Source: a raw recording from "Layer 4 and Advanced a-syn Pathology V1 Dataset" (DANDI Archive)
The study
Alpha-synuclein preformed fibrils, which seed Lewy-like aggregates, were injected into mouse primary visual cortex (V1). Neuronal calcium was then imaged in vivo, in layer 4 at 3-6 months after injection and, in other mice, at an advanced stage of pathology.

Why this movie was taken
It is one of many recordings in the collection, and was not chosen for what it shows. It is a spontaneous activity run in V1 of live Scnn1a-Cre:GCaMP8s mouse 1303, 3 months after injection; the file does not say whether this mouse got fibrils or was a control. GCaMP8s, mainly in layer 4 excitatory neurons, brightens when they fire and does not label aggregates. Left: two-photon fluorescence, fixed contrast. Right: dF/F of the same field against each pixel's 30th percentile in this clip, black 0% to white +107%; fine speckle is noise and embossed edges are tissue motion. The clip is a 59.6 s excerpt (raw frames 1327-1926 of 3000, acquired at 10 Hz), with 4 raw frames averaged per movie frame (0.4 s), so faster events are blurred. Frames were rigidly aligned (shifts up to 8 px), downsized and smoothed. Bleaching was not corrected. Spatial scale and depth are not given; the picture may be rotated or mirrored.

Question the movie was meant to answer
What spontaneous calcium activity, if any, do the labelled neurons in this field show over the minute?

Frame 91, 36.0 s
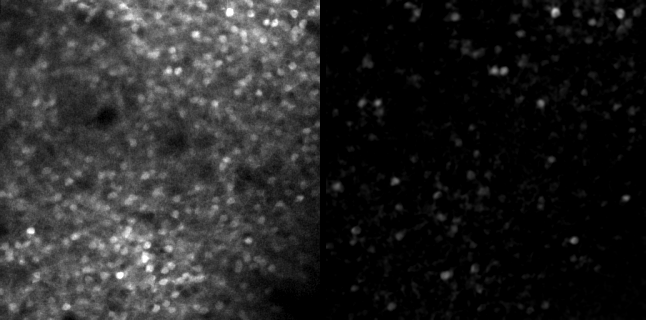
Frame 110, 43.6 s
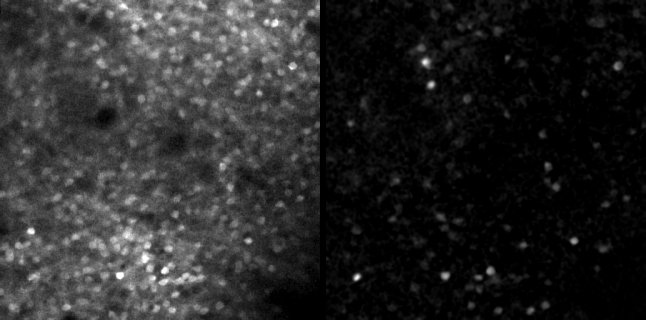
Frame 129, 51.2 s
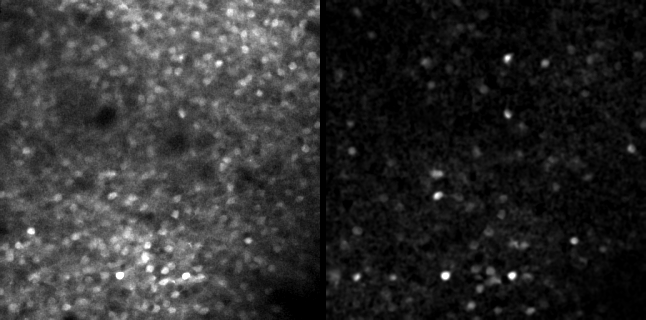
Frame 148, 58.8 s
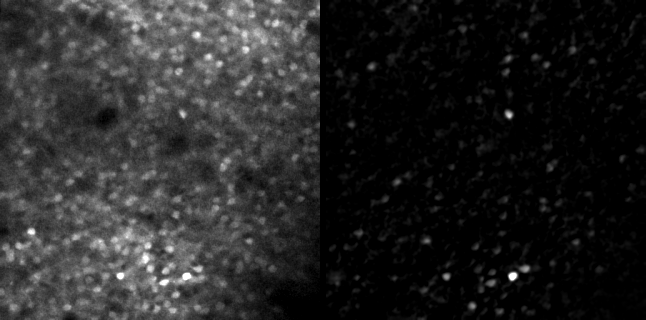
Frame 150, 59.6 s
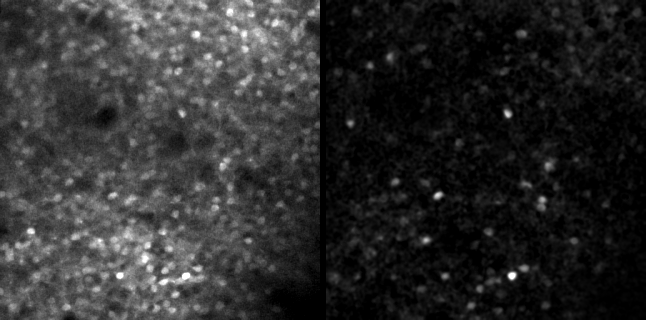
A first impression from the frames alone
Two non-touching neurons stay weakly elevated together for about 8 s, surge together, then diverge. In the close-ups both somata are faintly above background at 42.4, 43.6, 44.0, 45.6, 47.6 and 49.2 s, strong together by 50.0-50.8 s and still bright at 56.0-57.6 s. By 58.8-59.6 s the upper one fades while the lower persists. The notes describe only the surge. Their spacing makes optical spillover unlikely, and darker cells between them argue against a local brightness artefact. Inference: low-rate firing from shared input that later crosses into strong spiking, or two members of one distributed ensemble. A slow focus drift carrying both into the plane, or chance among many cells, could also explain it.

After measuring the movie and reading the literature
Two brain cells brighten together, perhaps by chance
Two separated visual-cortex neurons really did brighten slightly together for about eight seconds and then strongly together, once in one minute, but other pairs in the same clip did so about as often as chance allows, so no link between these two is shown.

One pair, one event: that is the whole count. The test that would decide the matter, whether the two cells rise together again across all 3000 raw frames, cannot be run here.

The reader saw correctly. Two layer 4 somata, one above the other and 56 pixels apart, are weakly raised from about 42 s, surge together at 50.0 s, and part company at the end. The weak phase survives every neuropil factor tried and most neighbours do not follow it. It is less distinctive than it looks. The upper cell had reached similar levels during 14-35 s, the lower one's rise lies within the range of quiet cells, and quiet pixels change their pattern as the plateau begins, so a small focus shift or diffuse activity may contribute. The surge is best read as calcium activity: the two largest rises among 302 candidate cells, with flat tissue between them.

What is not shown is that the two are linked. Within the plateau their fluctuations are almost unrelated (r 0.13), and after the surge begins they run in opposite directions (r -0.31). The overall correlation of 0.85 comes from slow shared steps, and a random time shift gives as much about one time in twenty, in a field with 1,312 far pairs to choose from. Pairs that show weak elevation and then a step in the same frame number 7 here, where jittering gives 6.7.

I had first explained the surge as part of a field-wide episode. A fresh test went against that: within 0.4 s of the pair's onset only 2 other cells begin a step, fewer than the 5 expected. There is an excess over 48.4-50.8 s, 20 against 10-12, but it mostly comes earlier and the window was chosen after the fact. So chance overlap and loose co-recruitment both stand.

A private link keeps some support: the shared onset frame, the top two increments, and the best correlation among 61 distance-matched pairs. Averaging to 0.4 s could hide unequal onsets.

The cells could not be found in other runs. Similar pairs occur in four of five other movies, beyond chance in one. Coactive neurons in spontaneous visual cortex are well described in layer 2/3, and heavy-tailed correlations in layer 4 of auditory cortex. No source paper was found, and the mouse's treatment is unknown, so nothing can be said about fibrils.

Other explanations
1. A specific link or private common input (about 0.12). For: same onset frame, top two increments, best of 61 distance-matched pairs, few others at that exact frame. Against: one event; plateau r 0.13, later r -0.31; same-frame pattern pairs at chance. The needed test, repeat over all 3000 raw frames or stimulation, cannot be run here.
2. Slow focal drift making the weak phase (about 0.1 as its main cause, larger as a contributor). For: quiet-pixel structure moves from about 0.1 to 0.5 as the plateau starts and from 0.65 to 1.0 around the surge; U's plateau shape over 14-35 s does not match its surge (spatial r 0.02; 0.40 over 36-41 s), with inactive-going neighbours in the patch. Against: D's does match (0.72, 0.73), neighbour medians are flat. It does not readily give a 0.4-0.8 s surge confined to these somata.
3. Optical spillover or neuropil (below 0.02): 56 px apart, unlike time courses, flat midpoint, robust to neuropil factor.
4. Fibril effect: untestable, treatment not recorded.

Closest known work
Nearest opened: PMC8376248 (passages read): spontaneous ensembles of coactive neurons in awake mouse visual cortex; same kind of coactivity, but L2/3, GCaMP6, multi-session. Left as new: only the weak-then-strong time course of one L4 pair, seen once.
PMC4338011 (passages read): spontaneous pairwise calcium correlations in mouse V1, mean r 0.023 awake, weakly falling with distance; L2/3, OGB dye.
PMC6737089 (passages read): ongoing L4 activity with heavy-tailed pairwise correlations, read there as common input or interaction; auditory cortex.
PMC8643497 (passages read): fibril-seeded mice show more spontaneous activity and higher pair correlations during whisking, not during stationary epochs; somatosensory L2/3, nine months.
PMC7318612 (passages read): focal-plane shifts alter intensity and apparent correlations, somata relatively little; bears on drift.
PMC10774145 (opening of abstract only): recurrent influence in V1; not opened.

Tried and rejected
My first draft leaned on a field-wide episode at the surge (15 ROIs in a 49.2-50.8 s window, a check, with no null of its own). With U and D left out, the matched null does not support it within 0.8 s of onset, so that claim is withdrawn to a post hoc excess in a wider window.
The pattern-pair excess in the main movie (47 v 28) is fragile: 47 v a jitter 95th percentile of 43, and 15 v 16 at a step threshold of 0.3.
Neuropil factors 0-1.2: no change. Same-mouse tracking: no registration. Two onset detectors put D's largest step at frame index 141 and missed this pair; local step maxima put both at 125. Regressing out 2-3 quiet-cell components turned the plateau negative, an over-correction; the related drop of r to 0.57 and 0.15 shows only shared slow timing. The a check drift index is 0 and 1 by construction and cannot separate focus from diffuse activity.
Processing: averaging four frames to 0.4 s could make unequal onsets look simultaneous; within-clip baseline in the right panel and the black field after 36 s make weak rises stand out; the excerpt, 600 of 3000 frames, hides whether the pair recurs. Averaging and excerpting cannot create the two rises, which are in the left panel too.
Not done: 10 Hz traces, all 3000 frames, optical stimulation.

